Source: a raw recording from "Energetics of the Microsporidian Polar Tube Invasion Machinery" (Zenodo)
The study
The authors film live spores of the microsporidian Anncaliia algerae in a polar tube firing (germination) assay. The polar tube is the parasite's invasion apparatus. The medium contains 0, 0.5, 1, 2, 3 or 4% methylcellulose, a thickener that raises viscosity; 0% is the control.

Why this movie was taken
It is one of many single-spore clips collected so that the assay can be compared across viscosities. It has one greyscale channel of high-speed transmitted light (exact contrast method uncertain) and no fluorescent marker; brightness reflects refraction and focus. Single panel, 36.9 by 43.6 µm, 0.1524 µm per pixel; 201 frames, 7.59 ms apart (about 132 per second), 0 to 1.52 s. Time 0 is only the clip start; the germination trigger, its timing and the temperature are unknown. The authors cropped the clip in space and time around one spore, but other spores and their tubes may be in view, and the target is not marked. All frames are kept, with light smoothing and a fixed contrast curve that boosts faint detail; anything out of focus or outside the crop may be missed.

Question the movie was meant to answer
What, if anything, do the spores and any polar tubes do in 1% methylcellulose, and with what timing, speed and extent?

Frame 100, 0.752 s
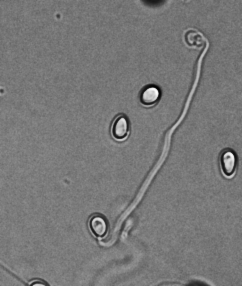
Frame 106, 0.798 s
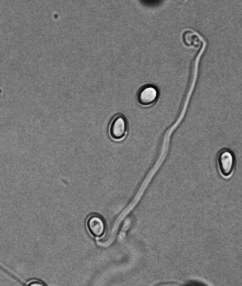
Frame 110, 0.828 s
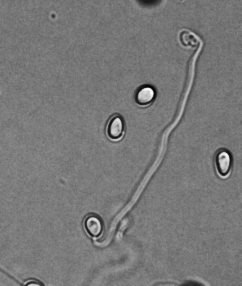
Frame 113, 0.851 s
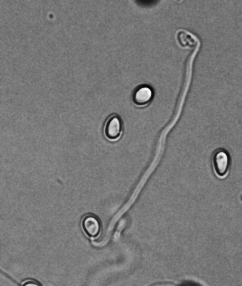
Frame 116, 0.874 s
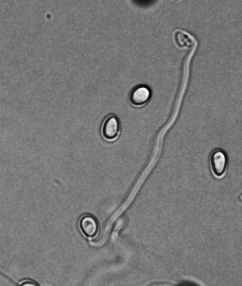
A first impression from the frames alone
A broad-to-narrow boundary moves along the tube during the pause, possibly a cargo front. At about 0.65-0.75 s the shaft just spore-side of the mid bend is broad and double-edged while the arm beyond is a narrow single line. By about 0.90-0.94 s the broad profile extends through the arm, roughly 15 µm farther. If this is a filling front, it moves at the order of 60-80 µm/s, slower than peak extension, and would make the pause a transit period. Published work reports that cargo-filled tubes are wider than empty ones. Progressive tilt out of focus gives the same appearance, and the emptied tube later also shows double edges.

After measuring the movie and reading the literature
Tube's moving wide stretch is probably a focus effect
The fired parasite tube does look wider near the spore first and farther out later, but within each stretch the widening does not travel outward as filling cargo should, and the light-dark reversals fit a thin tube drifting through focus.

The decisive tests, a z-stack and labelled cargo, cannot be run on this archive. The conclusion rests on one firing event plus controls.

When this Anncaliia algerae spore fires, its polar tube reaches most of its length, then largely pauses before a round sporoplasm appears at the tip around frames 158-166. The first reader saw the tube look broad near the spore and narrow beyond a bend, with the broad look later covering the arm, and suggested filling by cargo.

The broad and narrow stretches are real. At frame 90 the dark fringes are 1.34 um apart in the shaft by the bend and about 0.87 um in the arm; by frames 118-126 the arm has widened to 1.25-1.40 um. Overall the shaft does broaden before the arm. But this is not one front. Just below the bend, four of four bins broaden toward the spore. Near the base, four bins broaden outward over about 4 um, which fits a front. Across the ten arm bins there is no outward order. Synthetic outward fronts at 40-200 um/s were recovered every time, so one should have been seen in the arm. The same control shows that I cannot distinguish backward from near-simultaneous broadening by its sign.

The appearance fits a thin transparent tube drifting through focus. Before frame 80 much of the arm has a dark core; it fades, turns bright, then widens. A measured bright-field point response shows that sign change through focus, and microtubules show broad secondary fringes. The spacing is about ten times the reported tube diameter, so it is mainly optical. Immobile spores keep their appearance, so the tube itself probably moved in depth; that is inferred. Arm fringe energy also rises early, which either focus crossing or filling could give; shaft energy falls.

In two other movies with enough broadening bins, neither shows an outward trend (0 of 2). In one, a focus change shifts the tube's reversal point; in another, a boundary runs backward and then stays put while cargo emerges.

When cargo emerges here, fringe energy drops two- to fivefold while mid-shaft spacing hardly changes, though far-arm spacing does shrink. This loss seems to run from spore to tip, but full-length in only one of four movies, while the tube is moving. It is only a lead.

Cargo may travel during the pause, as earlier work hypothesises. The source-paper passages read describe no width front. This broadening adds no usable evidence for cargo transit.

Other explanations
1. Outward cargo-filling front (about 0.04). For: static phase, when transit is hypothesised; shaft before arm overall; outward order over 4 um near the base; arm energy rise; filled tubes are wider in cryo-ET (60-190 nm). Against: no outward order in the arm; broadening toward the spore below the bend; falling shaft energy; contrast inversion; a sub-0.2 um diameter change cannot directly add 0.4-0.9 um of spacing.

2. Cargo filling hidden under axial drift (about 0.06). For: nuclei enter the tube before full extension in published work. Against: nothing measured needs it; the shaft is already high-contrast at frame 54. Not excluded.

3. Microscope refocus or stage movement (about 0.02). For: lateral stage shift overlaps the interval. Against: broadening starts before most of that shift and immobile spores keep their appearance.

4. Tracing or display artefact (small). Against: visible in raw frames and straightened profiles. A monotone contrast curve does not move fringe minima, but spatial smoothing and averaging can shift threshold times, and the arm's own profile variation biases the order. Energies are affected by the asinh curve.

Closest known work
Nearest: PMC3928359 (opened, passages), measured bright-field phase point- and line-spread functions. The point-object central lobe goes from negative to positive through focus; a microtubule shows broad secondary fringes on defocus. Same: the optical behaviour. Differs: a microtubule scanned in z, not a living tube drifting.

PMC7526891 (opened, passages): A. algerae static phase 790 +/- 360 ms, hypothesised as cargo transit; dyed nuclei pause in the tube and move at 270 +/- 115 um/s. Same: the phase. Differs: labelled nuclei, no width front.

PMC10931468 (opened, passages): V. necatrix cargo-filled tubes over 120 nm, empty under 120 nm; stasis during sporoplasm passage. Differs: static cryo-ET snapshots.

PMC10942582 (opened, passages): source; proposes spore buckling drives final expulsion. Other search hits were not opened. Nothing biological is left as new in the broadening.

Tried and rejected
The simple trough-spacing measure gives outliers where the core is inverted or nested, so it was repeated with symmetric and subpixel versions. My first reading, that the arm broadens backward toward the spore, was narrowed: it used 8 of 10 arm bins, all 10 are not significant, and simultaneous broadening gives a similar negative correlation. The coarse phase-line simulation reproduces the sign flip and widening over 0.5-3 um on one side of focus, but is not monotonic beyond that and is not calibrated to this microscope. The first synthetic-control run ended in an error and was repeated. The emptying wave replicated only partly. Searches for a polar-tube width front returned no match in the titles and openings shown.

